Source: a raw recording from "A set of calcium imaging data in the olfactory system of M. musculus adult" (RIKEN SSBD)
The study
The authors use in vivo two-photon GCaMP imaging in adult mice at several stages of the olfactory system (sensory neuron cell bodies, their axon terminals in glomeruli, mitral/tufted cells) to compare activity during nasal airflow and during odors at several dilutions.

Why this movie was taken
It is one of many recordings, an increased-airflow trial from a series that also has odor trials such as benzaldehyde. It shows olfactory bulb glomeruli; that the signal is from mitral/tufted cell dendrites is inferred. GCaMP variant and airflow rates are not recorded. Artificial sniffing, one cycle per 0.6 s (inferred). Stimulus times are not recorded; onset at about 43 s is inferred from sampled trials of the series. Both panels show the same 509 x 24 µm strip, 0.66 µm per displayed pixel. Top: gray fluorescence, lightly smoothed. Bottom: dF/F against the mean of 36-41 s, 4 µm blur: black no change, red +30%, yellow +80%, white +150% or more, blue -25%, cyan -50%. 264 frames, 0.106 s apart, each the mean of 3 scans, covering 36.0-63.9 s of a 70 s recording. No motion or bleaching correction, so movement or focus drift can alter dF/F; detector offset is not subtracted. The trial was not chosen for its content.

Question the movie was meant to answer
Does the calcium signal in this strip change when nasal airflow is increased, and if so where, when and in which direction?

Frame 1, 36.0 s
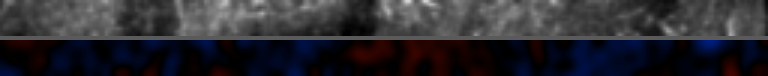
The strip crosses several olfactory bulb glomeruli, the neuropil balls where axons of sensory neurons sharing one odorant receptor excite the apical tufts of mitral and tufted cells. GCaMP, probably in those tufts, brightens as calcium enters during synaptic drive and spiking. The fine-grained bright stretches fit dendritic neuropil; the darker gaps between them are probably vessels or interglomerular space with few labelled processes.

In other work, many olfactory sensory neurons respond to the mechanical force of airflow as well as to odorants, so faster flow can excite glomeruli without added odor. Periglomerular and short-axon cells, largely inhibitory, can cut transmitter release from the axons and hyperpolarise the tufts, so a glomerulus could also be suppressed. The increased-airflow trial tests which effect dominates, and whether it differs between glomeruli.

For now the tufts appear to be at their resting level under the ongoing artificial sniffing. Calcium departs only weakly from the baseline mean: a faint rise in the middle of the strip, slight deficits in several stretches to either side, and no strongly active glomerulus. This patchwork could be sniff-locked or spontaneous activity, noise or slight movement, and one frame cannot separate them. Resting fluorescence also reflects indicator expression, so brighter neuropil need not be more active.

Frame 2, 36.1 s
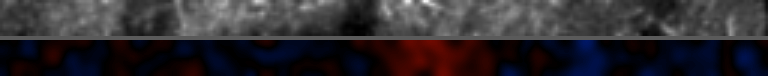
One stretch of neuropil in the middle of the strip, just beyond the dark gap, gains calcium signal almost as a unit: its weak, patchy rise becomes a continuous one of roughly 8-10% within 0.1 s. The active zone is about 70-80 µm wide, a plausible width for one glomerulus (median effective diameter about 78 µm in mouse [PMC12686850]), while the neuropil on either side stays near or slightly below baseline. Tufts in one glomerulus share the same receptor input and are coupled electrically and by glutamate spillover in other work, so they would be expected to rise together like this.

This comes about 7 s before the inferred airflow increase, so it is probably ongoing activity, perhaps one inhalation of the artificial sniff driving a sensitive glomerulus. The local coherence makes pixel noise less likely as the sole cause, though a brief focus shift remains possible. A return every 0.6 s would support sniff locking; two frames cannot show that.

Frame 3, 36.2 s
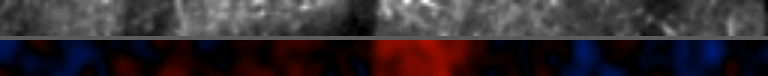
The glomerulus beside the dark gap keeps gaining calcium, and the rise now fills it more evenly. The tufts nearest the gap, which lagged at 36.1 s, have caught up to about 12-15% above baseline, close to the 14% average of the whole patch, while a faint fringe on the far side has faded. The signal now stops abruptly at the gap, as expected if the active dendrites end at the glomerular border. A climb over about 0.2 s fits GCaMP integrating a brief burst of synaptic input, probably from one inhalation, though sniff phase is unknown.

Any sideways tissue movement here is a small fraction of a micrometre, worth only a few percent at the gap's edge, and it cannot explain an increase across some 60 µm of neuropil. On the other side of the gap, slight deficits give way to a patchy, very weak rise, perhaps a smaller shared drive but still close to flicker. Farther patches remain slightly below baseline, too weak to call inhibition.

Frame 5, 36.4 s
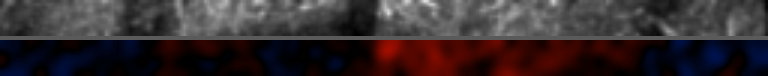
The neuropil next to the first active glomerulus now joins in. It rises patchily at 36.3 s and reaches roughly 5-10% above baseline by 36.4 s, as far as the next dark region. Active neuropil now spans about 175 µm, probably more than one glomerulus. Meanwhile, the first glomerulus, which peaked near 15% at 36.3 s, loses some of its evenness and slips back to about 11%, although the tufts at its gap edge stay high.

This order fits staggered drive: in other work, glomeruli with different receptors respond at different latencies within a sniff. Lateral excitation between glomeruli is less certain, and the outward extension over two frames does not establish a travelling wave. A slight focus shift could also produce a weak, broad rise.

Across the gap, the weak rise peaked near 3% at 36.3 s, together with the first glomerulus, and is now reversing. It is a small change, but coherent over some 110 µm of neuropil, so a weak shared input remains plausible. All this still precedes the inferred airflow increase, showing that the baseline itself fluctuates.

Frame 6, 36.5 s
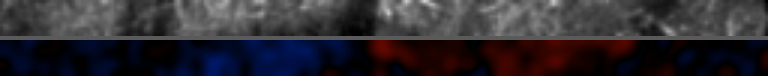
Calcium now falls on both sides of the central gap. The neuropil across the gap dips as a block, to roughly 5-7% below baseline over about 80 µm, while the first active glomerulus drops from about 11% to 4% above baseline and breaks up. Its neighbour falls least and holds most of its rise, with a near-baseline seam between the two. The neighbour began and peaked about 0.1 s later in this sniff, which fits a separate, later-driven unit, though one sniff cannot distinguish two glomeruli from two parts of a large one.

The shared fall suggests the declining phase of one sniff rather than active glomeruli silencing a quiet one. Baseline here is a 5 s mean, so any tuft with rhythmic calcium must fall below it between peaks; the first glomerulus stays above it because it started higher. Inhibition by periglomerular and short-axon cells is possible but not needed. The far end barely changes, which argues against a uniform brightness change.

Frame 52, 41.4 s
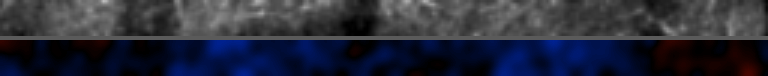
The bulb is already following the artificial sniff before the inferred airflow increase. Since 36.5 s, calcium in the neuropil across the gap and in the first active glomerulus and its neighbour has risen and fallen about every 0.6 s, the sniff period, with swings of roughly 5-10%. The three move nearly in step, so the dip across the gap at 36.5 s was a recurring trough rather than lasting inhibition. In other work, tufted cells lock to the sniff without added odor, at least partly through mechanosensation [PMC7378796].

The latest cycle is typical. The first glomerulus climbs from about 8% below baseline at 40.9 s to 6% above at 41.1 s and falls back; its neighbour makes a smaller rise at the same moment but only reaches baseline, and the neuropil across the gap peaks near 4% and drops to about 7% below. The far end shows no clear rhythm.

Under these swings, the first glomerulus has sunk slowly from about 9% above to 4% below baseline on sniff-cycle average, and its neighbour by a few percent, while the rest stays level. Drive there may be falling, or focus drifting. Later airflow effects must exceed both the sniff swings and this drift.

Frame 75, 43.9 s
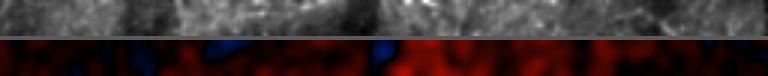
The first active glomerulus, beside the dark gap, may be giving its first response to the faster airflow. After several more small sniff-sized swings, its tufts sink to about 8% below baseline at 43.3 s and recover slowly, then jump by 11 points to roughly 9% above baseline within the last 0.1 s, up to 15% in places. The neighbouring neuropil joins with a weaker rise to about 7%, so calcium is up across about 150-175 µm, the territory that was co-active at 36.4 s. The abrupt shared rise fits a synchronous volley of sensory input, probably from one inhalation, about 0.9 s after the inferred onset.

The rise is no larger than baseline swings, so airflow is not yet established as its cause. Across the gap, tufts climb in the same step from about 5% below to 3% above baseline, a change of nearly the same size from a lower start. A small deficit along the gap's edge may reflect tissue displacement of less than half a micrometre, which does not explain the sudden wide increase. Persistence or recurrence over several sniffs would be the stronger evidence.

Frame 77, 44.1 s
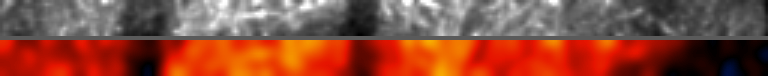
Nearly every glomerulus in the strip is now being driven together. The rise at 43.9 s looks like the leading edge of this response: the first active glomerulus climbs from about 9% to 43% above baseline in 0.2 s, well beyond the earlier swings. The one across the gap starts nearer baseline, about 3%, yet also reaches 43% by 44.1 s. Both pass half of their first rise at about 44.0 s, within a few hundredths of a second of each other. The neighbouring neuropil and the stretch beyond the second dark gap reach roughly 32% and 24%.

A synchronous volley from many sensory neurons would recruit glomeruli this broadly, with little difference in latency but clear differences in gain. Mechanical activation by faster airflow is the likely cause, about 1 s after the inferred onset, although trace odorants carried by the air could contribute. The gaps change much less, the last 50 µm or so stays near baseline, and the same dendritic texture brightens in place, which argues against focus drift or uniform brightening. Calcium is still climbing, so its peak and persistence are unknown.

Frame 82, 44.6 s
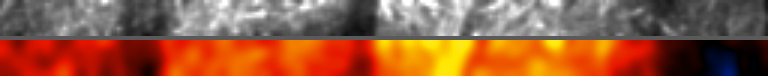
The first volley has peaked, and the glomeruli now part ways in how long they hold calcium. All the driven neuropil jumps again by 44.2 s, with the two glomeruli flanking the central gap both averaging about 60% above baseline and reaching 75% in patches. The one across the gap then decays steadily to about 38% by 44.5 s, and the stretch beyond the second gap sags from about 28% to 20%. The first active glomerulus does not decline, and its neighbour loses only a few percent.

Because the indicator is presumably the same throughout, this difference probably reflects circuitry: longer sensory firing or recurrent tuft excitation where calcium holds, and earlier adaptation or periglomerular inhibition where it falls. Calcium cannot tell these apart.

At 44.6 s the first glomerulus climbs again, to about 80% in places, and the decaying stretches tick up slightly. That is about 0.6 s after the main rise began, as expected for a second inhalation adding to residual calcium, but one step is not yet a rhythm. The far end remains near or below baseline, so the drive is not universal.

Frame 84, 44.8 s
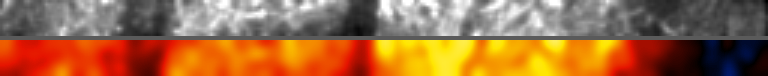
A second volley of sensory input is now reaching the same glomeruli, and the tick at 44.6 s was its start. Calcium rises again in all the driven neuropil, fastest by 44.7 s and then more slowly. The first active glomerulus climbs to roughly 70-90% above baseline and its neighbour to about 55-75%; the one across the gap regains about 45-55%, and the stretch beyond the second gap about 30-35%. The dendritic texture brightens in place, so focus drift is an unlikely cause.

The shared restart, about 0.6 s after the first rise, strengthens the case for inhalation-locked drive, though two volleys are not yet a rhythm. The first glomerulus and its neighbour add to calcium that had barely decayed. The one across the gap recovers only partly, still below its first peak, as receptor adaptation, synaptic depression or periglomerular inhibition could produce.

The far end stays slightly below baseline in shifting patches: undriven, but too weak and unstable to call suppressed.

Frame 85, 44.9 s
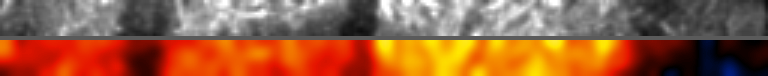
The second volley has passed its peak in every driven glomerulus at once. The one across the central gap falls from about 50% to 41% above baseline, the first active glomerulus by the same 10 points from 76% to 66%, its neighbour from 65% to 60%, and the stretch beyond the second gap from 35% to 31%. The split after the first volley, when the first glomerulus held its calcium while the one across the gap decayed, is therefore not clearly repeated.

A shared fall fits the end of a synchronous sensory burst, with calcium clearing from the tufts before the next inhalation. The remaining difference is relative: the fall is about a fifth of the rise across the gap, an eighth in the first glomerulus and less in its neighbour, whose drive may end slightly later. The earlier hold in the first glomerulus may have reflected calcium still building up toward its second peak. One 0.1 s step cannot settle this.

The second dark gap also falls, from about 18% to 12%. It holds little labelled neuropil, so this is probably mostly stray light from its flanking glomeruli, or a few processes crossing it, rather than a separate response. The far end remains undriven.

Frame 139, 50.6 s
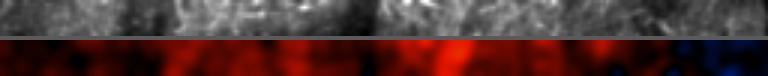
The bulb follows the faster airflow sniff by sniff, but each volley adds to a lower level of calcium, so most of the early response has been lost. Since 44.9 s all the driven glomeruli have risen and fallen together about every 0.6 s. In the first active glomerulus successive peaks shrink from 63% at 45.3 s to about 30% by 47.2 s, after which calcium levels off. By 50.6 s it stands near 19% above baseline, its neighbour and the glomerulus across the central gap at about 11-13%, and the stretch beyond the second gap near 4%. The slow fall in the first glomerulus has a time constant of roughly 1.7 s and ends on a plateau, not at rest.

Continued locking shows that sensory input still arrives with each inhalation; its effect has weakened, probably by receptor adaptation or presynaptic inhibition of axon terminals. In other work, habituation to a 30 s odor was mainly peripheral [PMC4585128]. The end of the faster airflow is less likely, because in the benzaldehyde trial of the same field the drive lasts until about 55.5 s. The far end, slightly below baseline, changes little, which argues against bleaching or dimming of the whole strip. The upturn at 50.6 s, strongest in the first glomerulus, is the start of the next sniff transient.

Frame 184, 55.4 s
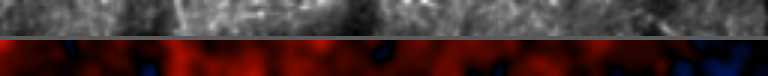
The bulb has held a weak, sniff-locked response for five seconds instead of returning to rest. From 50.6 s to 55 s the first active glomerulus averages about 15% above baseline and still rises and falls with each 0.6 s sniff, peaking at 16-28%. Its neighbour and the glomerulus across the central gap average 10-12% and peak together with it. Each sniff swing is only slightly larger than before the airflow increase, so what the faster airflow adds here is mainly a raised mean. Maintained input at an adapted level would do this, with calcium from one inhalation not fully cleared before the next.

Over the last sniff, the first glomerulus and its neighbour peak near 20% at 55.0 s and fall to about 7% by 55.4 s. The glomerulus across the central gap peaks near 14%, falls to 3% by 55.2 s and is already rising again, leading the others by a few hundredths of a second, as it does through most of the plateau. This suggests a slightly earlier drive there.

The tufts along its border with the second gap stay brighter still, about 15-20% above baseline. Tissue displacement of a third of a micrometre accounts for only about 3% of this, so most is probably local activity. The far end stays undriven.

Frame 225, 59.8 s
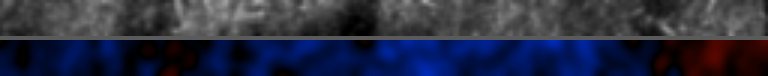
The driven glomeruli have lost their raised calcium and now sit below rest. The plateau ended abruptly: from 55.5 s calcium fell almost together in the first active glomerulus, its neighbour and the glomerulus across the central gap, crossed baseline at about 56.3 s, and by 57.0 s was about 11%, 9% and 7% below it. The end of the faster airflow is the likely cause, because in the benzaldehyde trial of the same field these glomeruli also drop from about 55.5 s.

The deficit then persists. Over the latest sniff the first glomerulus moves between about 8% and 14% below baseline, its neighbour between 6% and 11%, and the one across the gap between 4% and 10%; the stretch beyond the second gap is barely below. Each still turns up once per sniff, so inhalations continue to drive the tufts from a lower level. Fatigued sensory neurons, presynaptic inhibition or outlasting periglomerular inhibition would weaken that tonic drive.

The far end, undriven by airflow, stays near baseline and rises to about 5-7% only at 59.8 s, within earlier swings. This sparing argues against uniform bleaching. The dendritic texture largely persists and sideways movement is under half a micrometre, but slight focus drift remains possible.

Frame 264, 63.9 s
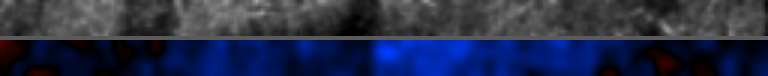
The first active glomerulus and its neighbour stay below rest, and the deficit has deepened by a few percent over four seconds instead of recovering. Through this last sniff, the first glomerulus lies at roughly 14-20% below baseline, evenly across its width including the gap edge, and its neighbour at about 11-14%. These two also gave the highest second peaks early on, so lasting receptor fatigue, presynaptic inhibition or periglomerular inhibition after strong drive would fit. Against that, the first glomerulus was already sinking slowly before the airflow increased, so a slow loss of drive or focus may add to the deficit.

The glomerulus across the central gap comes within about 1% of baseline at 63.3 s, falls to about 11% below by 63.7 s and turns up slightly by 63.9 s. The other two make smaller swings close to the same time, so rhythmic drive persists in all three, on a lowered mean. The stretch beyond the second gap and the far end stay within about 5% of baseline, so uniform bleaching is unlikely, but slow focus drift remains possible.

Calcium therefore changed in both directions: broad excitation from about 44 s, a sniff-locked plateau to about 55.5 s, then a later local deficit. One trial without a known airflow offset cannot prove that this deficit is suppression.

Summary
Sensory axons excite mitral and tufted cell dendrites within glomeruli, and local interneurons restrain them. GCaMP, probably in those dendrites, reports the resulting calcium. From 36 to 43.8 s the driven glomeruli already followed the artificial sniff, with nearly synchronous swings of roughly 5-10% every 0.6 s, while the first active glomerulus and its neighbour sank slowly. At 43.9-44.2 s all except the far end were excited within a few hundredths of a second of each other. A second volley about 0.6 s later carried the first active glomerulus to about 76% above baseline at 44.8 s.

Sniff-locked volleys continued throughout, on a mean that fell with a time constant of about 1.7-2.1 s in the three strongest glomeruli and levelled off by about 48 s. A weaker plateau, about 15% in the first glomerulus, lasted until about 55.5 s, as partial adaptation would produce. Calcium then dropped within 1.5 s, crossed baseline near 56.3 s and stayed below it to 63.9 s, still swinging with each sniff. The same glomeruli drop from about 55.5 s in the benzaldehyde trial of this field, so this step probably marks the end of the faster airflow.

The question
Largely answered for this trial. Calcium rises in nearly all the neuropil about 1 s after the inferred airflow onset; 44.1-44.9 s show it best. The strongest rise is in the first active glomerulus (76%), its neighbour (65%) and the glomerulus across the central gap (59%), with a weaker one beyond the second gap (35%) and none at the far end. The increase far exceeds the baseline swings, is synchronous and keeps the dendritic texture, so neural excitation is well supported. It partly adapts but persists for about 11.5 s. The deficit at 57-63.9 s, 8-17% in these three glomeruli, is less secure: focus drift, local bleaching or the decline already present before the response could contribute. Airflow as the cause rests on inferred times and one trial, and trace odorants are not excluded.

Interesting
1. Airflow raises the mean more lastingly than the rhythm. During the plateau each sniff swing is only about 1.4 times its baseline size, yet the mean is 10-15% higher. The glomerulus across the gap leads the first one by about 0.04 s there, but lags it by about 0.045 s during the benzaldehyde plateau, so sniff timing may depend on stimulus. Confidence is moderate for the mean, low for the timing, which is below the frame interval. Test: sniff-triggered averages over many trials at a faster frame rate, then imaging of sensory terminals with and without GABA-B block.

2. The deepest late deficit lies in the first active glomerulus and its neighbour, possibly fatigue or lasting inhibition. Confidence is low: these two were already declining before the response. They behave almost identically under benzaldehyde, so they may even be parts of one large glomerulus. Test: no-airflow trials, a calcium-independent reference fluorophore and longer recordings.

3. The far end ignores airflow although it contains responsive dendrites: in the benzaldehyde trial of the same field it rises to nearly 100% above baseline. Insensitivity of its receptor to flow is the simplest reading, although inhibition could also hide weak input. Confidence is high for the sparing in this trial, moderate for the cause. Test: graded filtered airflow in the same field, with sensory terminals imaged and glomerular borders mapped.

